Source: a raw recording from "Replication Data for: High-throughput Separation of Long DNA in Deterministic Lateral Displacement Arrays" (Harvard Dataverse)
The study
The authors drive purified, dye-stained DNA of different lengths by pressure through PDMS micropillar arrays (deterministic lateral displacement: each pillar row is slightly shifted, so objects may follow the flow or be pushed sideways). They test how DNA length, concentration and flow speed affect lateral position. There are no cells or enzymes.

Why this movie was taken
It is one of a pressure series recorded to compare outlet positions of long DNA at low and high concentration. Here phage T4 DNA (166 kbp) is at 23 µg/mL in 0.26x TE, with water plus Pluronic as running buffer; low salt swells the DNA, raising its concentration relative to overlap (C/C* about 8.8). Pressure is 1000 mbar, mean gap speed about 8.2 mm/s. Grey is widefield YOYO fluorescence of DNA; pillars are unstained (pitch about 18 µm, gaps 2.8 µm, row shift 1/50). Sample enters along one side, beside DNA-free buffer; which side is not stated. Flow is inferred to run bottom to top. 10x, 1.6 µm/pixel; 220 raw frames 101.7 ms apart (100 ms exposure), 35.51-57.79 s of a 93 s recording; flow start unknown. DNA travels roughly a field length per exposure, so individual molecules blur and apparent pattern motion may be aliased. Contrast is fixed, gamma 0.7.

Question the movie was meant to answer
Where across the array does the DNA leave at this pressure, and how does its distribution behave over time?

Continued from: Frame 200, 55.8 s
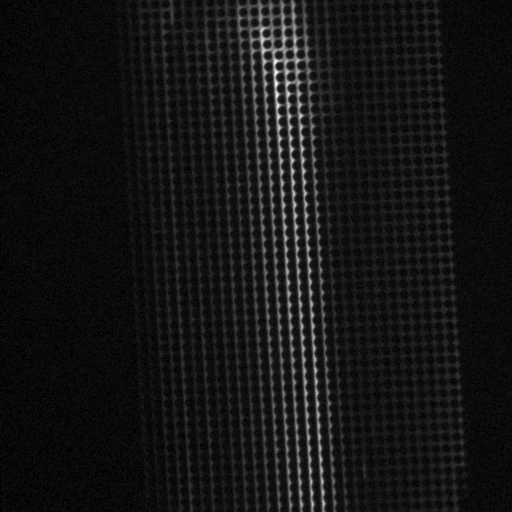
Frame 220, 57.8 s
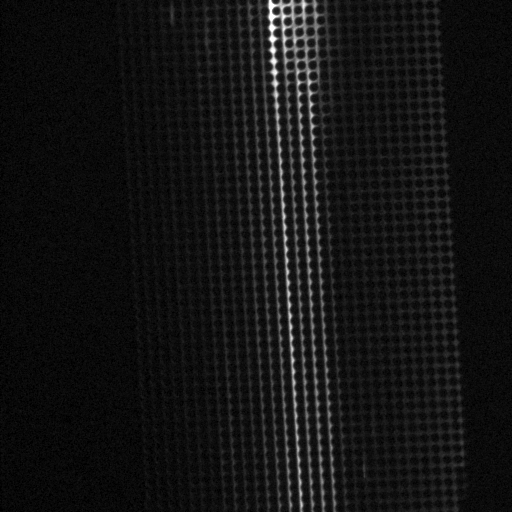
The DNA stream completes one build-up, passes through a weaker phase and ends the recording within another strong one. By 56.1 s the oblique patch has become a compact block with stepwise bridges past the edge. By 56.5 s it has shrunk mainly to one dense lane. A small block at 56.8 s gives way to an oblique spread at 57.1 s, then to two swollen, beaded lanes by 57.5 s. At 57.8 s one beaded lane flanks a dimmer block about three lanes wide on its edge side, again fitting entangled coils lingering in slow pockets.

Along the whole field, the broad population brightens through 56.8 s, then loses its outer lanes, while the densest inlet lane ends about two lanes inward. Upstream instability or uneven entry therefore probably still redistributes supply. After 22 s the DNA keeps a preferred exit region, but its lane-by-lane distribution remains irregular and unsettled, unlike steady size-based bumping.

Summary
Pressure drives an entangled solution of long T4 DNA, about nine times its overlap concentration, through offset pillars. Shear in the gaps probably stretches the coils, so lane choice depends on collective elasticity as well as molecular size. Throughout 35.5–57.8 s, DNA forms a dense, sharp-edged band beside a dimmer, broad population. Within roughly the last ten to twenty rows before the outlet end of the field, the band repeatedly fills the spaces around pillars, then collapses into one or two lanes, often beaded, and clears. Strong build-ups peak near 36.4, 37.3, 38.5, 40.5, 47.4, 49.8, 51.7, 52.9, 54.8, 56.0 and 57.4 s, with weaker ones near 41.6, 42.5, 43.5, 44.4, 45.4, 46.3, 48.5, 50.8, 53.9 and 56.7 s. They recur about once per second (0.97 Hz) throughout, with variable strength and one long gap (38.5–40.5 s), and within most pulses filling sweeps from inner lanes toward the sharp edge. The inlet end of the field shows no such beat. Separately, the sharp edge wanders by up to five lanes and the broad population widens, dims or splits into tiers. These changes enter at the inlet end and travel downstream at about 2–4 mm/s, so they arise upstream, probably from instability or uneven entry. In related arrays, concentrated λ DNA repeatedly accumulates in and is shed from vortices between pillars (PMC10893274), at about 1 Hz for one flow direction past triangular pillars (PMC10603618). Such shedding is a likely cause here, though vortices are not resolved. In the 10 mbar recording of the same sample, DNA fills the same outlet pockets steadily. Outlet geometry therefore probably sets where DNA spreads, and fast flow makes it pulse.

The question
The movie answers it partly. At the downstream end of the field, the brightest lane usually lies 50–67% across the array, measured from the broad-population side. The sharp edge moves between about 53% and 70%: compare 35.5 s (farthest out), 38.0, 42.7, 52.2, 53.8 (farthest in) and 57.8 s. A weaker population occupies many lanes toward the near wall. The distribution never settles in these 22 s, so a time-averaged profile is more meaningful than one exit position. In the companion recordings at 10–200 mbar, the band lies beside that near wall, brightest about 20% across, so the exit position shifts far across the array by 1000 mbar. Going downstream, the pillar columns lean toward that wall by about 1/46, close to the stated 1/50. Bumping should therefore push DNA toward it, and the DNA is probably displaced less at 1000 mbar. The entry side is not shown, so the amount of displacement stays unknown, and only the dilute recordings could show whether concentration is the cause.

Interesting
1. DNA bridges stepwise around pillars into lanes past the sharp edge (38.4–38.6, 42.7, 53.1 s), away from the side favoured by bumping. Entangled coils may cross columns collectively, which would degrade sorting. I am confident of the pattern and moderately of its cause, since the outlet geometry may also spread the flow. Tracer beads with short-exposure, high-speed imaging could separate diversion from recirculation and aliasing.

2. Beaded lanes outlast neighbouring blocks (37.6, 40.8, 50.3, 52.2 s). Coils may linger in slow pockets under elastic tension along a column. I am moderately confident. Sparse labelled T4 in unlabelled T4, imaged at high magnification, would show residence and stretching; varying salt or viscosity would test whether the 1 s beat follows the relaxation time.

3. Short streaks stay in place among moving lanes, one near the outlet on the broad side (clear at 52.2 and 57.8 s) and a faint one near the inlet beyond the sharp edge. They could be DNA hooked on or adsorbed to pillars; extended DNA stuck at the trailing edge of pillars has been seen in related arrays (PMC10893274). I am unsure, since stained debris would look similar. Stopping flow should make tethered DNA recoil, and DNase should remove it.

